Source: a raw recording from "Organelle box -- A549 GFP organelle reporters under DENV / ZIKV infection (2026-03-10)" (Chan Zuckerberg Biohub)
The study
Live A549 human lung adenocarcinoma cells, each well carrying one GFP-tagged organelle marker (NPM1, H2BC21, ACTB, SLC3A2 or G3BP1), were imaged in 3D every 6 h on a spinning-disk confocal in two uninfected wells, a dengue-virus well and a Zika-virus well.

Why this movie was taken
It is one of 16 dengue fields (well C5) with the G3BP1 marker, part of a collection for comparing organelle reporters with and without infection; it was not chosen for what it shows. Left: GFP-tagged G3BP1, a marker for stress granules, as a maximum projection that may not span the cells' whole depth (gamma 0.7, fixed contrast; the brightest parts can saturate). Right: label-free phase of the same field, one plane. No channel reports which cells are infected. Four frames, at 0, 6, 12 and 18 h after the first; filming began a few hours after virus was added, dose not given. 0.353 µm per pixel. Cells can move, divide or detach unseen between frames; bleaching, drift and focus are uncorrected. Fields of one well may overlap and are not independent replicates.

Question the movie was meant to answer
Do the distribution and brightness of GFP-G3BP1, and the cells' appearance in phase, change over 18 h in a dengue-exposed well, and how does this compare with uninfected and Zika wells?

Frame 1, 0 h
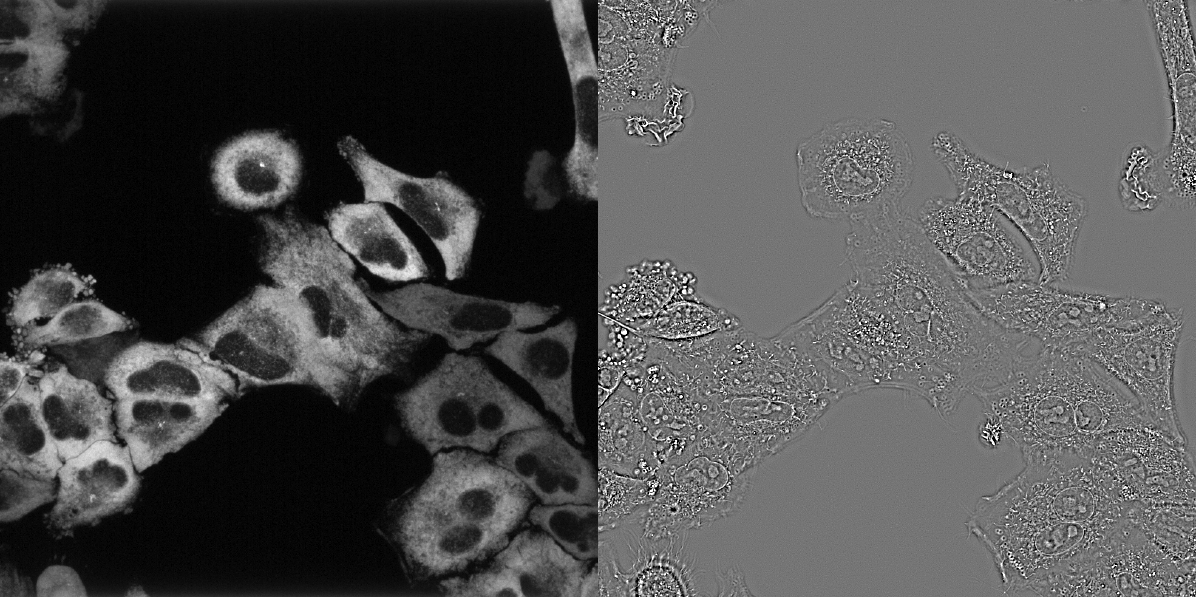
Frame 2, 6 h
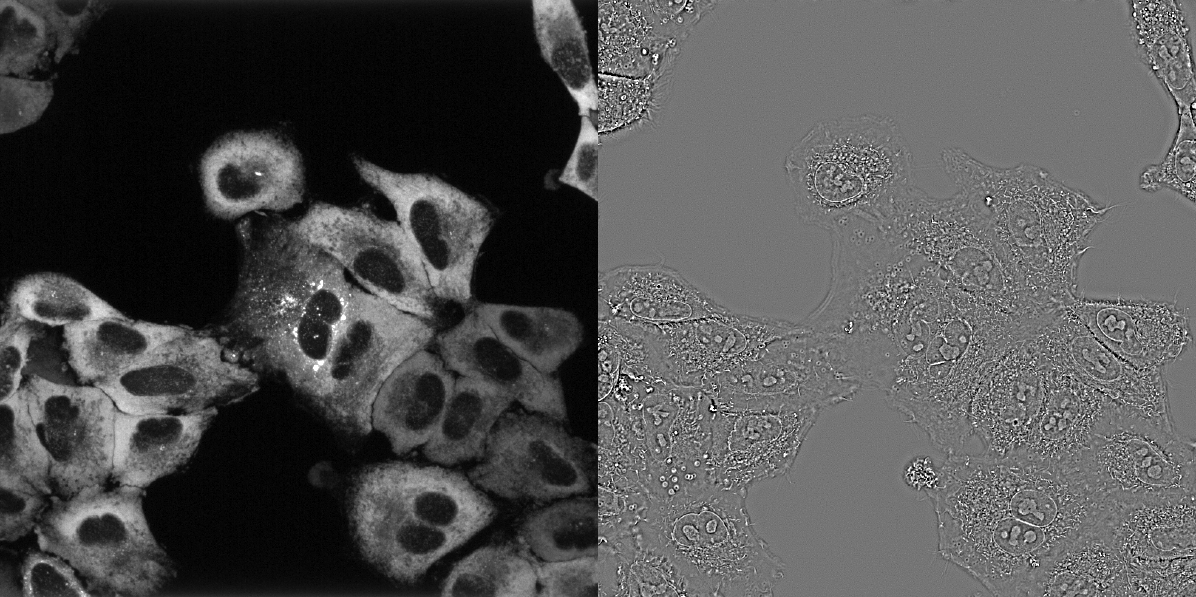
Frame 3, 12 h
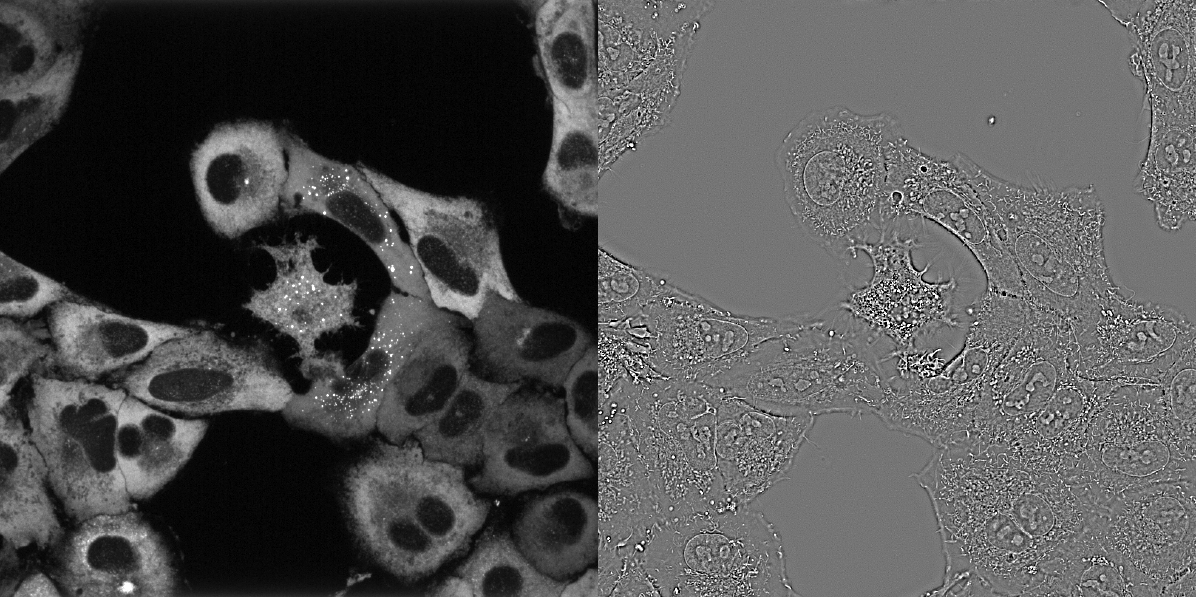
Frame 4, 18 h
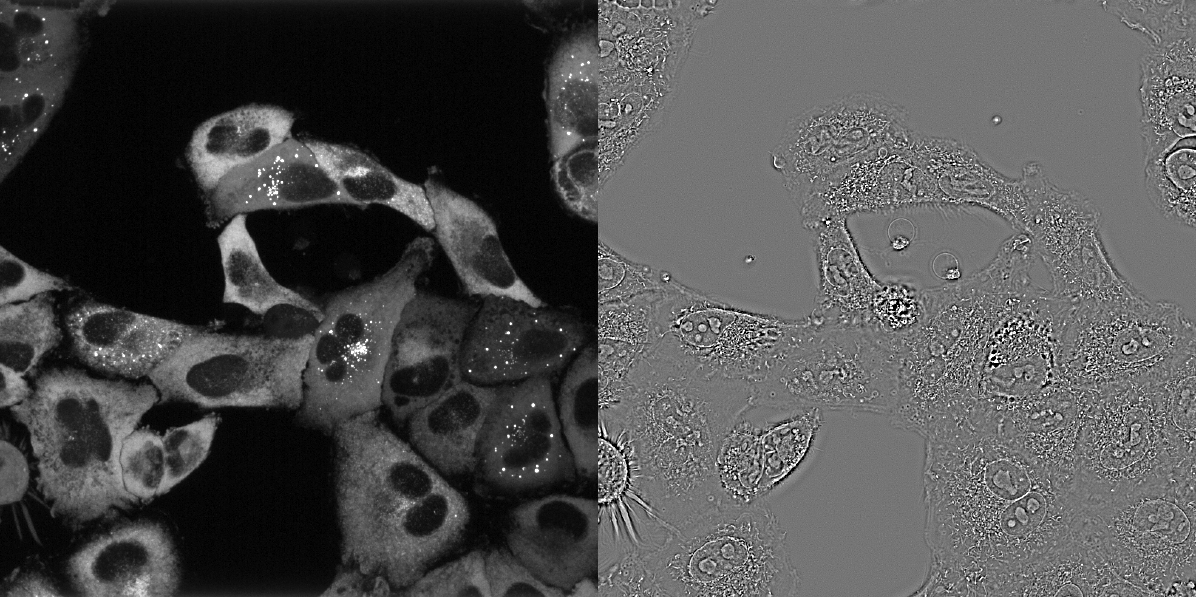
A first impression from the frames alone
G3BP1 condenses asynchronously: first one cell, then two of its neighbours, then cells in separate islands. The frames show about one, three and seven cells with scattered granules at 6, 12 and 18 h, while touching neighbours stay dispersed. The 12 h step is contact-clustered, but the 18 h step includes islands that do not touch the first cell. Inference: unequal infection timing or load with late PKR activation fits, and a local signal from the dying first cell may add to it. The background describes the marker and the question but does not predict granules. Dengue is often reported to suppress them. Infection is unmarked, there is one dengue well, and 6 h gaps can hide cycles of assembly and dissolution.

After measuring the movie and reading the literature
Dengue-exposed cells form G3BP1 granules at different times
In a dengue-exposed well, a protein that is normally spread through the cell gathers into bright dots in one cell, then a few, then seven or eight of about 28 by 18 hours; the same happens in the two other dengue fields and one Zika field opened but not in the two uninfected ones, while the cause, and any spread from neighbour to neighbour, remain untested or unsupported.

What cannot be tested comes first. Nothing marks infected cells, there is no inactivated virus, and no readout of PKR or RNase L. Cause and granule type are therefore inference.

What is seen is clear. G3BP1 normally lies evenly in the cytoplasm. In this dengue-exposed field no cell has scattered granules at 0 h, one has at 6 h, two bordering cells and a retracting cell at 12 h, and seven or eight of about 28 at 18 h. A spot detector gives 0, 20, 58 and 116 clustered spots. Across three dengue fields 22 of 92 hand-marked cells are granular at 18 h. All three further virus fields opened repeat it; neither of two uninfected fields does, their only hits being debris and a thin process. With one well per virus, this is repetition, not independent replication.

Could processing make it? Brightness and sharpness fall while granules rise. A maximum projection can stack granules from different heights and raise their contrast, and a limited depth can hide some and delay an apparent onset; but uninfected wells went through the same projection. Gamma was undone. Saturation is no evidence, as an uninfected field has more saturated pixels, and a looser detector, since replaced, fired on cell edges in all wells.

Unequal infection timing or load is the best-supported reading. In A549, dengue-4 and Zika raise phosphorylated eIF2α late, through PKR, and dengue-2 activates RNase L in many but not all infected cells. "Late PKR activation" may be the wrong branch: wild-type A549 are reported to form RNase L-induced bodies, smaller and rounder than stress granules. Granules here are round, near 1 µm. Against this branch, a crude nuclear-to-cytoplasmic ratio showed no shift (p=0.23).

The suggested signal from the dying first cell is weak. Two of two new responders at 12 h were neighbours (p=0.04-0.08, post hoc), but granule-granule contacts at 18 h are near chance: 8 against 6.6 expected, p=0.31. The test has little power. Paracrine G3BP1 granules are known for calicivirus.

Later fates vary. Two of two matched cells in this field stay granular from 12 to 18 h; in DENV_15, scattered granules give way to clumps at one place; some DENV_14 cells could not be followed.

No result is reported in the record and no paper was found. The nearest paper opened, PMC8177694, shows cell-to-cell differences in RNase L activation in dengue-infected A549 in fixed cells. What is left is the live order of onset: a new case of a known kind.

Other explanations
1) Canonical PKR stress granules rather than RLBs (about 0.4 within the main explanation): FOR, PKR is active at this time, a review says flaviviruses do not inhibit G3BP1 so PKR activation leads to stress granules, some granules reach 2 µm. AGAINST, wild-type A549 are said to make only RLBs in response to dsRNA. 2) Local paracrine signal from the first, dying cell (about 0.07 as main cause): FOR, 2 of 2 new responders at 12 h are neighbours, and paracrine G3BP1 granules exist. AGAINST, distant islands respond, most neighbours stay dispersed, no excess of contacts in three fields (8 against 6.6, p=0.31). Low power; a small effect is not excluded. 3) Local virus spread or infection shared by sister cells (about 0.15 as a contributor, compatible with the main explanation): adjacent positive nuclei in DENV_15; lineage unresolved. 4) Phototoxicity, ageing or reporter overexpression (about 0.04): AGAINST, same marker and schedule, no scattered granules in two uninfected fields; diffuse GFP level does not differ between granular and dispersed cells (p=0.16-0.59). 5) A non-viral effect of the inoculum or a difference between wells (about 0.12): one well per virus and no inactivated-virus control, so it cannot be excluded; delayed asynchronous onset in both virus wells argues against it. 6) Focus, display, projection or saturation artefact (about 0.01).

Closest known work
Nearest: PMC8177694 (opened, passages read): DENV2 in A549; infected cells frequently activate RNase L, some do not; the mRNA export block varies in time among cells. Same: virus, cell line, cell-to-cell heterogeneity. Differs: fixed smFISH, no live G3BP1 sequence; that live order of onset in the same field is all that is left as new. PMC10830107 (opened, passages read): G3BP1 assemblies in A549 after dsRNA, ZIKV or WNV; RLBs smaller and more spherical than stress granules; no single-cell onset timing in what I read. PMC11234502 (review, opened): RLBs in flavivirus infections, concentrating sfRNA in DENV, ZIKV, WNV. PMC10653888 (opened): late PKR-dependent eIF2α phosphorylation in A549; no granule passage found by my search words. PMC5225315 (opened): DENV suppresses stress granules in Huh7 but cites few sporadically oscillating granules in DENV-infected Huh7. Same: sporadic granules; differs: cell line, rarity. PMC6613768 (opened): states granules are absent in DENV infection; ZIKV in Huh7 (its abstract, a check: ZIKV disrupts arsenite-induced granules). PMC8976915 (opened): paracrine G3BP1 granules from calicivirus-infected cells, inducible in A549. PMC13336449 (opened): sfRNA moving to RLBs in DENV/ZIKV-infected A549. The key RLB paper they cite (J Biol Chem 2020) was not opened.

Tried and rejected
First spot detector was dominated by cell edges and did not separate controls well; replaced. Neighbour clustering at 18 h: no excess. Diffuse GFP level as predictor: no difference. Nuclear-to-cytoplasmic ratio: no difference, p=0.23, some nuclei badly placed, inconclusive. General persistence of granules: not claimed. In DENV_14 the granular cells at the left at 6 h could not be followed; cells near one of them look dispersed at 12 h, so dissolution or movement is possible. The detector undercounts dense juxtanuclear clumps, so counts are for scattered granules.

